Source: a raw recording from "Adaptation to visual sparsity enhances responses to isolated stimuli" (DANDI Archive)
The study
The authors image genetically targeted neurons of the motion-vision pathways in the optic lobe of living, head-fixed fruit flies viewing light and dark patterns, and ask how they adapt to stimulus sparsity, that is, whether contrast changes are rare and isolated or dense.

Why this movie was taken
It is one of many recordings, across cell types and flies, collected to compare visual responses; it was not chosen for what it shows and may be uneventful. A SPARC-labelled subset of direction-selective T4/T5 neurons (R59E08 SPARC-I-GC6f; R42F06) expresses GCaMP6f, brighter when calcium rises. Female, 2-7 days old; one optical plane. Top: fluorescence. Bottom: difference from each pixel's median in this clip (grey none, white brighter, black dimmer), so steady signal disappears there. The clip is one minute, starting 3.7 min into a 17 min recording; 195 frames, each averaging 4 raw frames, about 0.31 s apart at the stated 13 frames/s (the file also carries a conflicting rate of 3). Smoothed, background-subtracted, fixed contrast. Stimulus identity and times are not recorded; scale and orientation are unknown. Speckle is photon noise; paired black and white edges may be tissue motion, faint stripes stray stimulus light.

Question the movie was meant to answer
Does calcium change in the labelled T4/T5 neurons during this minute, and if so where, when and how locally?

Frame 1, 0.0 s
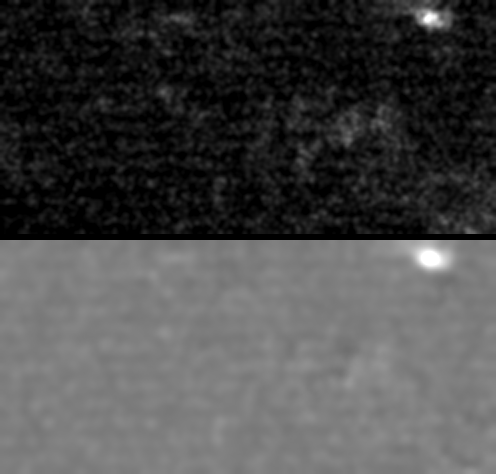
T4 and T5 neurons are the first direction-selective cells in the fly's motion pathway. From other work, T4 dendrites in the medulla respond to moving light edges and T5 dendrites in the lobula to moving dark edges. Each cell compares inputs from neighbouring points of the eye, depolarises most for one direction, and sends its axon to one of four lobula plate layers. Depolarisation opens voltage-gated calcium channels, and GCaMP6f reports the calcium, decaying over a few hundred milliseconds, so brief responses should last only a frame or a few here. Because SPARC labels only a subset of cells, a response can be confined to one neuron's arbor or terminal. The study asks how such responses depend on whether contrast changes are rare or dense.

As the clip opens, one small site already holds raised calcium: a compact spot at the edge of the field is bright and far above its own median for this minute, so this is not just strong resting label. It is probably a single dendritic tuft or axon terminal, though the plane does not identify which. The fainter labelled patches of neuropil sit near their medians, so activity is local. The rise began before the clip, and its trigger is unknown.

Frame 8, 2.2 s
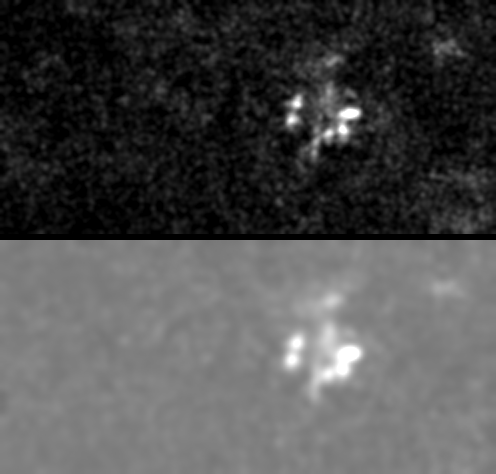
The labelled T4/T5 processes are responding one after another. The spot that was active at the start loses its calcium within about a second, while a neighbouring site just inside it rises from 0.3 s, is strong by 0.6 s and then fades slowly. From 1.5 s a separate, deeper arbor begins to rise, and by 2.2 s it holds the strongest signal in the field: several bright, bouton- or tuft-like points, a thin connecting branch and a separate pair of points to one side that joined last.

The arbor was faintly visible in the same place beforehand, so this is calcium entry rather than tissue moving into the plane. Because these cells are arranged retinotopically, a contrast edge crossing neighbouring receptive fields could produce this order, but separate local stimuli could too. The late pair may be another neuron or a later-driven part of the same one. Most of the remaining neuropil stays at its median, so the drive is local.

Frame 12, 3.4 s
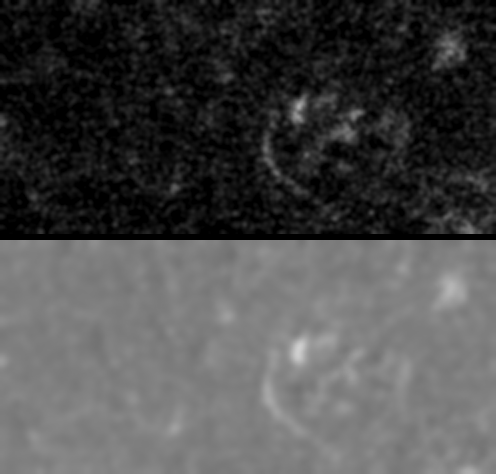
The driven arbor is clearing its calcium, and its parts do so on different schedules. The outermost point of the main cluster peaks at 2.2 s, while its inner point and the separate pair are strongest at 2.5 s. The pair is still strong at 2.8 s, when the main cluster has lost about a third to half of its signal, and both are much weaker by 3.4 s. The pair starts about one frame after the main cluster and holds on longer, which favours separate drive, probably to another T4/T5 neuron with an offset receptive field, though a delayed compartment of the same cell remains possible. The fall within about a second fits channels closing and calcium being pumped out or buffered, blurred by the indicator's own decay.

Meanwhile the tuft that had followed the first edge spot rises again, reaching a modest second peak by 2.8 s. This repeat is out of spatial order, so it probably reflects another process sharing that site. A thin curved process, absent at 3.1 s, rises at 3.4 s just beyond the fading pair. It could be a neurite carrying calcium; a slight focus shift could also reveal it, but it lies next in line after the pair.

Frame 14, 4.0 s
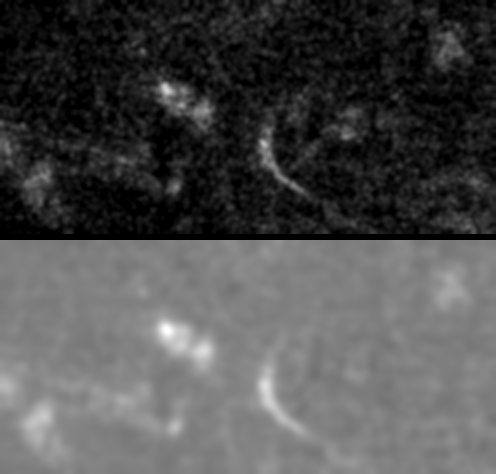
Calcium now rises in labelled T4/T5 processes on the far side of the curved neurite, as the earlier arbor finishes clearing. An elongated cluster with two main lobes, barely above its median at 3.7 s, is the strongest signal by 4.0 s, so most of its rise took about one frame. Such a fast, compact onset fits voltage-gated calcium entry into a dendritic tuft or terminal, probably of a neuron with a different receptive field. Activity has now passed in spatial order from the edge spot and its neighbouring tuft to the arbor, the separate pair, the curved neurite and this cluster. Because T4/T5 cells are arranged retinotopically, a contrast edge crossing successive receptive fields is the likeliest drive, though the stimulus is not recorded.

The curved neurite strengthens steadily from 3.4 to 4.0 s in the same place. The tissue moves only slightly, and the neurite takes its turn in the sequence, so calcium within it is likelier than a focus shift. Beyond the new cluster, fainter patches and a diffuse band also rise from 3.7 s, suggesting weaker drive to several processes. The edge tuft gives a third modest rise at 3.7 s, outside the main order.

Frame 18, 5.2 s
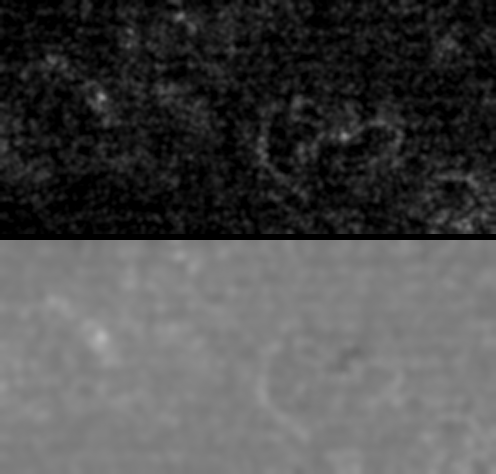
The second wave of T4/T5 activity peaks and clears. The two-lobed cluster is strongest at 4.3 s, has clearly dimmed by 4.6 s and is near its median at 5.2 s. A rise of a frame or two followed by a fall over about a second matches the earlier arbor, as expected if a brief depolarisation opens calcium channels and extrusion, buffering and the indicator's own decay set the slower fall.

The curved neurite peaks at 4.0 s, just before the cluster, and fades over the same second without leaving its place, which further favours calcium in the neurite over a focus shift. Its similar decay does not show that it belongs to the cluster's neuron. The weaker patches and diffuse band also subside, mostly by 4.9 s.

Drive keeps moving away from the starting edge: a faint patch joins the cluster's outer side at 4.3–4.6 s, and a small spot farther out, slightly raised at 4.9 s, peaks at 5.2 s. This extends the spatial order by two more sites, strengthening the case for a moving contrast edge, although these last responses are weak.

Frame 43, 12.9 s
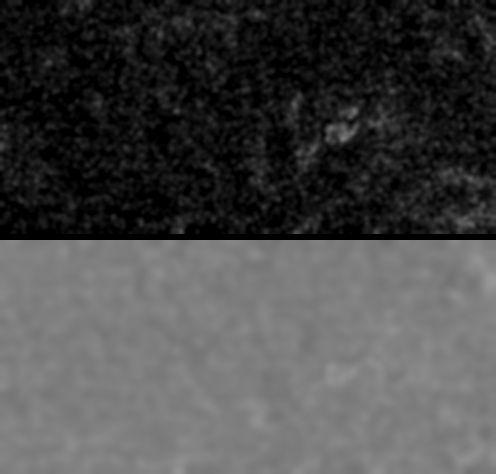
The first ordered wave ends one step farther out, and after a quiet spell the central arbor is weakly driven without a wave around it. A site beyond the outer spot rises at 5.5 s just as that spot fades. Calcium has therefore passed in spatial order from the starting edge to the far side in about 5.5 s. Voltage spreads through a small neuron far faster, so a contrast edge crossing successive receptive fields is the likeliest explanation. The curved neurite is near its median by 5.5 s, in step with its neighbours, and leaves only a faint trace near 6.5–6.8 s, when slight tissue movement could contribute.

The arbor's points are slightly raised at 9.2 s and strongest at 10.5–10.8 s, at no more than about a third of their first response, then close to median by 12.9 s. A diffuse patch beside them is already up at 10.2 s, as is a small spot elsewhere in the neuropil. The points keep their arrangement as they brighten and dim, which favours renewed calcium entry over movement. The cause could be a weaker contrast change in the same receptive field, but no ordered progression is visible this time.

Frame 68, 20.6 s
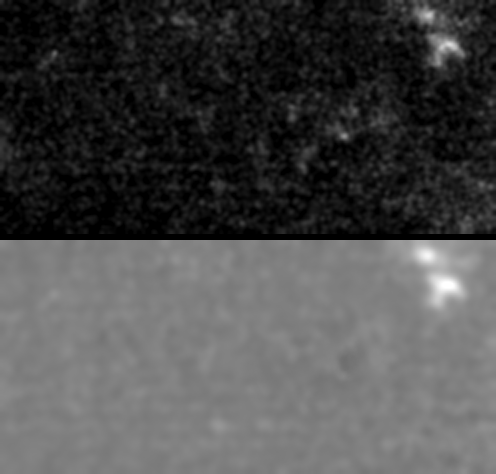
Calcium crosses the labelled T4/T5 processes again, this time in the opposite direction, and ends strongly at the field's edge where the clip began. Two far sites rise in turn at 14.8 and 15.1 s, in the reverse of their earlier order. The inner end of the central arbor responds clearly at 17.5 s, a short process beside it at 18.5 s, and neighbouring arbor points weakly at about 19.1 s. The edge spot rises from 19.4 s and peaks at 20.3 s; the forked tuft beside it, still at its median then, is the brightest structure by 20.6 s. A contrast edge moving the other way would explain this reversed order, although the stimulus is not recorded.

The sites recruited have changed too. The separate pair and the two-lobed cluster, strong in the first wave, stay at their medians, while the arbor's inner end, nearly silent then, now responds. From other work, T4/T5 neurons have an average direction index near 0.8 (PMC5582866), so opposite direction preferences probably explain the difference, though a change in contrast polarity or speed could also contribute. The tissue barely moves during this interval, which favours calcium entry over a focus shift.

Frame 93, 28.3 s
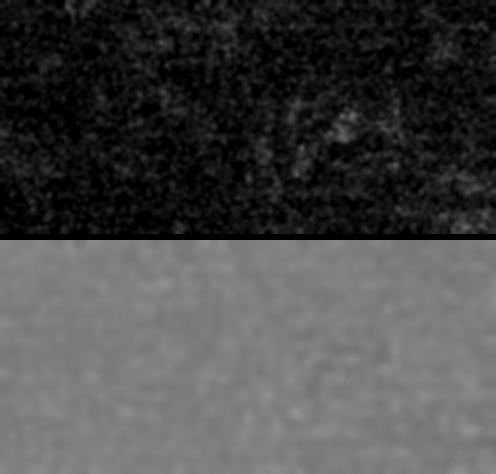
The labelled T4/T5 processes at the field's edge clear their calcium and the local network falls quiet. The outer spot is back near its median by 21.8 s, while the tuft just inside it is still moderately raised and returns close to its median by 23.1 s. The outer site therefore both rises and clears first, as it did at the clip's opening, which supports the same pair of sites being driven again in the same order. Two neurons with offset receptive fields would explain this, but so would two compartments of one cell with different drive or clearance.

At 24.6 s two faint points reappear at the tuft, perhaps a weak further calcium entry, but they are gone by 25.8 s and barely exceed the noise. The central arbor keeps its faint resting label at or slightly below its median, without a clear response. Nothing convincing follows to 28.3 s, so either effective stimuli were absent or they missed these cells' receptive fields or preferred directions.

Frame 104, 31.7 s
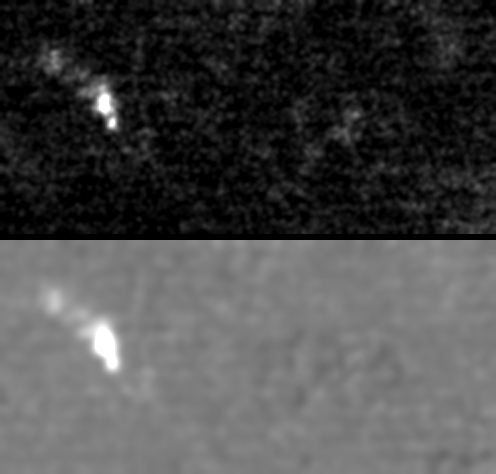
Calcium returns to the labelled T4/T5 processes on the far side of the field, at the two sites that opened the previous wave, and in the same order. The outer site rises weakly at 29.5–29.8 s along with a thin process leading from it, fades by 30.5 s and is driven again, more strongly, by 31.1 s. At 31.7 s it is dimming while the compact two-lobed cluster just inside it, at its median at 31.1 s, has become by far the strongest signal, with a faint bridge between them. Both sites responded only weakly at about 5 and 15 s, so this stimulus suits them better, perhaps through its speed, contrast polarity or direction.

The two sites stay separate while the tissue shifts only slightly, so local voltage-gated calcium entry is likelier than movement. The bridge could be a shared neurite or overlapping processes. Voltage spreads along a small neuron in milliseconds, so a lag of several hundred milliseconds favours successive visual drive, probably to neurons with offset receptive fields. The repeated order makes a moving edge likelier than unrelated local stimuli.

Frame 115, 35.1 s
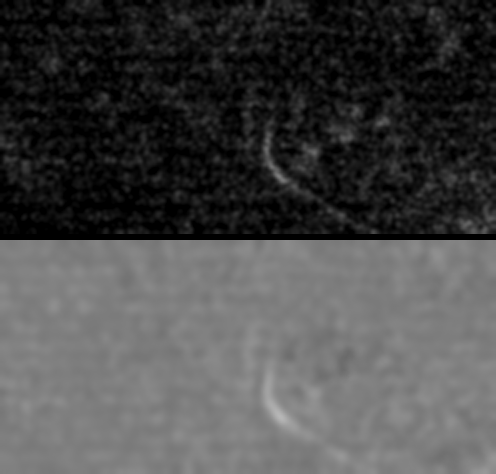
The far T4/T5 processes clear their calcium as activity steps inward toward the central arbor. The two-lobed cluster has dimmed sharply by 32.3 s, is weak at 32.9 s and is near its median by 33.8 s. It lost much of its signal in the first 0.6 s, as expected once channels close and extrusion and buffering take over. A faint patch just inside it, barely raised at 31.7 s, is brightest at 32.0–32.3 s, then fades. Three sites peaking in spatial order strengthens the moving-edge reading, though the last is weak.

A thin straight process follows at 32.9–33.2 s. It lies in neuropil near the patch, so it could be a neurite carrying calcium, but the tissue is displaced most at this time and may have revealed it. From 34.8 s the curved neurite next to the arbor brightens, in the same place as in the first wave. It stayed at its median at 32–33.5 s while the displacement was as large, so movement alone does not explain it. Its turn comes after the far sites, as a wave travelling toward the arbor would predict, so calcium entry is now likelier than a focus shift.

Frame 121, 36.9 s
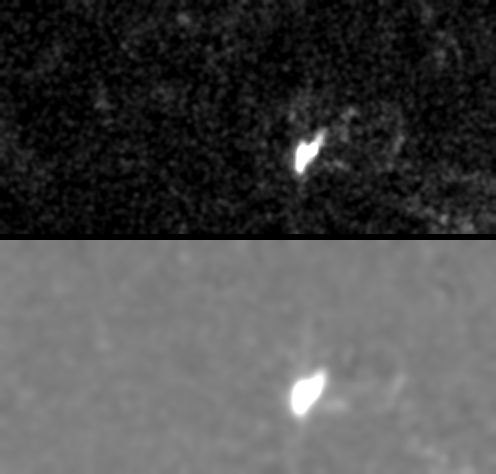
The wave reaches the central T4/T5 arbor, and one compact part of it is strongly depolarised while the rest stays near its median. This inner end is only faintly labelled until 36.0 s, then rises clearly at 36.3 s and is intense at 36.6 s. At 36.9 s it is still at the display limit, so its peak cannot be timed. This climb through successive frames suggests that voltage-gated calcium entry continues or repeats for several hundred milliseconds, probably in a single dendritic tuft or terminal. It is the same part that responded at 17.5 s, also in a wave travelling from the far side, and it hardly responded to the opposite wave at the start; a preference for this direction would explain that. The short neighbouring process also rises at 36.3 s, as it did at 18.5 s, but is fading by 36.9 s, so it probably belongs to a separately driven process, or to a more weakly driven compartment of the same neuron.

The curved neurite is brightest at 35.7 s, dimming at 36.0 s and lost by 36.6 s. It peaks between the far sites and the arbor in both travel directions, so calcium passing through it in turn is likelier than a moving focal plane.

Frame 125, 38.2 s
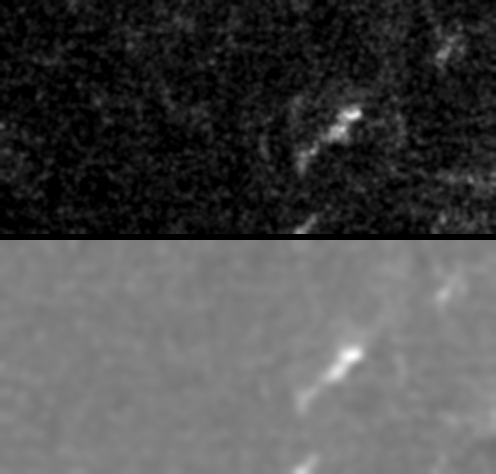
The strongly driven inner end of the T4/T5 arbor clears its calcium while adjoining arbor points are driven in turn. It stays at or near the display limit until 37.2 s, drops by 37.5 s as separate bouton- or tuft-like points become resolvable, and is weak by 38.2 s. Its neighbours are only slightly raised at 37.2 s. The far point leads at 37.5 s, the nearer one is stronger at 37.8 s, and the far point is brighter again at 38.2 s.

That order argues against calcium simply diffusing outward from the inner end, and a lag near one second is too slow for voltage spread within one neuron. Separate visual drive to neighbouring neurons is likelier, although the thin bridge could be a shared neurite. Activity is still moving through the arbor toward the edge where the clip began, as a moving contrast edge would require.

A separate process at the field's border also rises from 37.5–37.8 s, and the tuft beside the edge spot begins a modest rise at 38.2 s. Both lie outside the arbor, and the tuft's start is early for its place in the sequence, so it probably holds more than one driven process.

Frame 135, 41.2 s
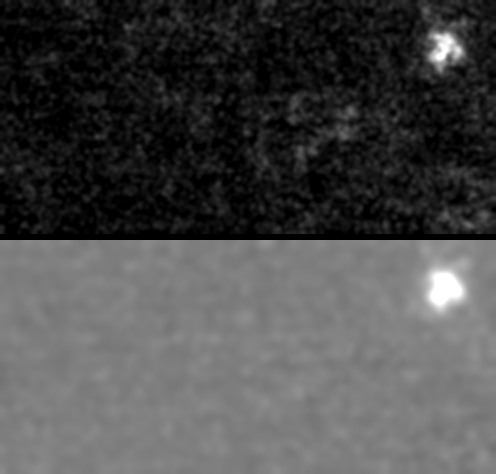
The arbor points that had begun to rise now respond at full strength, and the wave then reaches the tuft at the edge where the clip began. The points reach the display limit by 38.8 s, hold it at 39.1 s, dim sharply by 39.7 s and are near median by 40.6 s. They brighten and clear almost together, so they probably belong to one neuron's tuft or terminal, and the earlier staggering looks less like separate cells. The arbor's inner end stays weak throughout, which supports its being driven separately.

The edge tuft is modestly raised at 38.5–38.8 s, returns to its median by 39.7 s, begins again at 40.9 s and is intense by 41.2 s, while the arbor stays near its median. That favours fresh voltage-gated calcium entry over movement. The main peak falls in its place in a wave crossing from the far side since about 30 s, roughly twice as slow as the earlier waves, so a more slowly moving edge would fit. The early rise coincides with the arbor's response, as the tuft's second rise did at 2.8 s, suggesting that the site also holds a process whose receptive field overlaps the arbor's.

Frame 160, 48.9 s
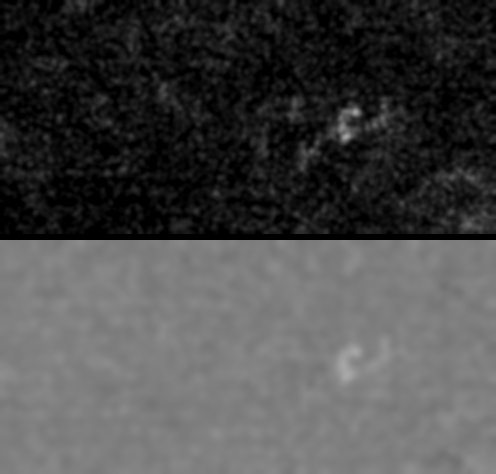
The slow wave ends at the edge pair, and a brief, weaker wave in the same direction follows. By 42.5 s the tuft is only moderately raised and the edge spot beside it, slightly raised at 41.2 s, now nearly matches it; by 43.7 s only a trace of the spot remains. Here the tuft leads the spot, whereas the spot led at the opening and at 20.3 s. A changing order argues against one compartment simply feeding the other with a fixed delay and favours separately driven processes.

After a quiet spell, the far cluster rises at 46.2 s, the arbor's inner end at 46.5 s and its outer points at 47.1–47.4 s. Activity thus crosses from the far side into the arbor within about a second, much faster than before, as expected if a faster edge passed; it recruits fewer sites and the edge pair stays near its median. The points are near median by 48.0 s, then modestly raised again at 48.9 s with a thin side branch, perhaps weak further calcium entry. The curved neurite barely brightens at 46.5 s although the tissue is displaced as much as at 35.7 s, again suggesting that its stronger signals were calcium.

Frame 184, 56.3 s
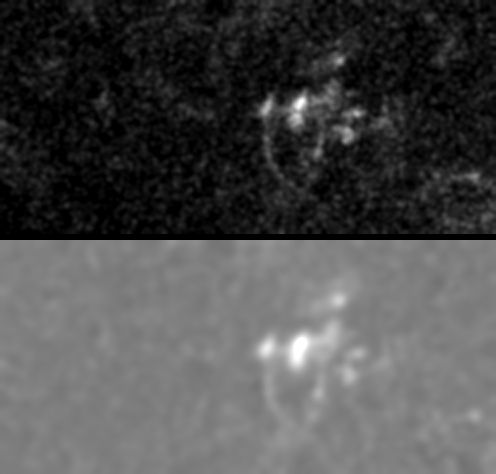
After several quieter seconds, calcium again crosses the labelled T4/T5 processes from the edge pair inward, the direction of the first wave. The tuft responds first, at 53.5 s, and the edge spot peaks at 54.2 s as the tuft clears. At 55.1 s two arbor points and their connecting branch are bright; the outer one then fades while the inner one remains moderately raised. By 56.3 s the separate pair of points last driven at 2.5 s has become intense, with a neighbouring tuft, a diffuse patch and an outlying process that leads slightly at 56.0 s. A contrast edge crossing successive receptive fields would explain this order, although a faint process elsewhere at 55.1 s lies outside it.

The separate pair was strong in the first wave and nearly silent in every wave from the far side, whereas the arbor's inner end shows the opposite pattern and stays near its median now. Neurons with opposite direction preferences would produce this split. Two thin curved neurites also appear. One runs from the neighbouring tuft and may fill with calcium as the tuft depolarises, though slight tissue displacement at this time could add to these faint signals.

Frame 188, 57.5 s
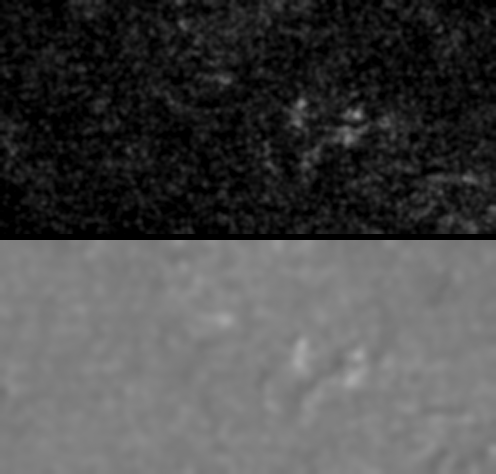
The separate pair of T4/T5 points takes in more calcium and then clears it as the wave moves on. The pair climbs to the display limit at 56.6 s, when the tuft beside it has already lost about half its signal, so the tuft peaked earlier and was probably driven separately. The pair is clearly dimmer at 56.9 s, weak by 57.2 s and only slightly raised at 57.5 s. Losing most of its signal within about 0.6 s fits channel closure, with extrusion, buffering and the indicator's own decay setting the fall.

The curved neurite running from the tuft all but vanishes within one frame, at the same time as the tuft dims. An oblique process joining the arbor's points stands out by 56.9 s, and paired edges flank it by 57.5 s. The tissue is displaced slightly throughout these frames, which explains the paired edges and makes the arbor's modest remaining signal doubtful. Because the displacement continues while the neurite disappears, falling calcium is the likelier reason for its loss. A faint spot on the arbor's far side at 57.5 s lies next in line beyond the pair, but it is still weak.

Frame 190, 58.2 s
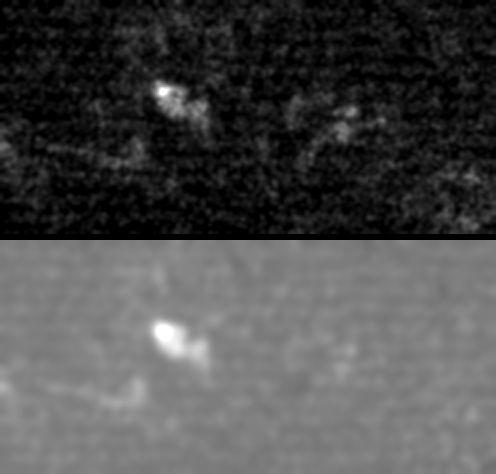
The wave reaches the two-lobed T4/T5 cluster that it also crossed at 4.3 s, and calcium there rises abruptly. The cluster, with at most a trace of signal at 57.8 s, is intense by 58.2 s. Its outer lobe reaches the display limit while the adjoining lobe is more moderately raised. Most of the rise took one frame, which fits strong depolarisation opening voltage-gated calcium channels in a dendritic tuft or terminal. The lobes could be unequally driven parts of one neuron or two neighbouring cells. The cluster was silent in the waves from the far side, as expected if its neurons prefer the present direction.

The faint spot questioned at 57.5 s peaks at 57.8 s and fades by 58.2 s. It lies between the separate pair and this cluster and takes its turn between them, which makes weak visual drive there likelier. Meanwhile the central arbor settles close to its median.

A thin process with a hooked end and a small edge spot also appear at 58.2 s, in the places where a diffuse band and patch accompanied the cluster at 4.0–4.3 s. Their return in step with the cluster favours calcium entry over tissue movement.

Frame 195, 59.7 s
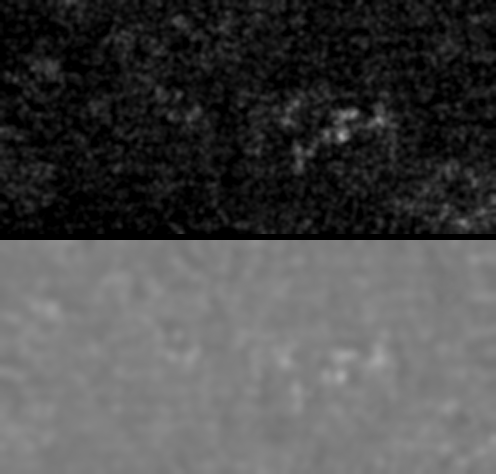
The two-lobed T4/T5 cluster clears its calcium within about a second as the wave steps just beyond it. At 58.5 s both lobes are already dimming, the outer more steeply, while two faint patches appear just past the outer lobe. By 58.8 s the patches are nearly gone and both lobes are weak; by 59.1 s only a trace remains. Patches beyond the outer lobe rising as the cluster falls continue the wave away from the starting edge, in the same order as at 4.3–4.6 s.

The hooked process and edge spot fade on nearly the same schedule, making calcium there likelier, though movement remains possible. From 59.1 s the central arbor's points and branch are modestly raised, but their outline keeps changing, so weak calcium entry and a focus shift cannot be separated. A faint patch near the outermost far site at 59.4 s is weakening by 59.7 s; it would be the wave's last step, but it is close to the noise.

Across this minute, calcium rose in brief local episodes that mostly formed ordered waves in two opposite directions. Different sites responded to each direction, as direction-selective neurons should, but without stimulus records a moving edge remains an inference.

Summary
T4 and T5 neurons compare signals from neighbouring points of the eye. From other work, moving light edges drive T4 and dark edges drive T5, with one preferred direction per cell; depolarisation opens calcium channels, and GCaMP6f reports the calcium. Here the labelled processes responded in brief, local episodes that mostly formed ordered waves. From 0.0 to 5.5 s calcium rose at an edge spot and tuft, then the central arbor, a separate pair of points, a curved neurite, a two-lobed cluster and two far sites. From 14.8 to 20.9 s activity crossed from the far sites to the edge, and from about 30 to 42.5 s it did so again, more slowly and strongly. A weak, fast wave reached the arbor from the far side at 46.2–47.4 s. From 53.5 to 58.5 s the first direction returned. Strong rises often took one or two frames and cleared within about a second. Contrast edges crossing retinotopically arranged receptive fields would explain this pattern, though stimuli are not recorded.

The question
Yes, calcium changed, locally and repeatedly. The strong events are clear: 0.0, 2.2–2.5, 4.3, 17.5, 20.3–20.9, 31.1–31.7, 36.6, 38.8, 41.2, 54.2, 56.6 and 58.2 s. Each involved compact tufts or terminals while most neuropil stayed near its median. Weak arbor signals at 10.5, 48.9 and 59.7 s are less certain; slight tissue displacement may contribute to some of them. The movie cannot identify T4 versus T5, single neurons, stimuli, or any effect of sparsity.

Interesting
1. Sites favoured one direction of travel. The separate pair and two-lobed cluster responded strongly at about 2.5–4.3 s and 56.6–58.2 s but hardly in waves from the far side, while the arbor's inner end did the reverse (17.5, 36.6 and 46.5 s). Opposite direction preferences are likely; I am fairly confident, but speed or contrast polarity may have differed between waves. Repeated edges of known direction, speed and polarity would test it.

2. The edge pair changed its order: spot before tuft at 0.0–0.9 and 20.3–20.9 s, tuft before spot at 41.2–42.5 and 53.5–54.2 s. The order did not follow the direction of the wave. A fixed delay within one cell is therefore unlikely; separate neurons, perhaps with different contrast polarity or direction preference, are likelier, with moderate confidence. Mapping each site's receptive field with light and dark edges would decide.

3. The curved neurite peaked at 4.0 and 35.7 s, taking its place between the arbor region and the far sites in both directions, and stayed dark at 32–33.5 s despite as much sideways displacement. Calcium is likelier than a focus shift; confidence is moderate, because focus was not measured. A calcium-insensitive red marker in the same cells would separate the two.

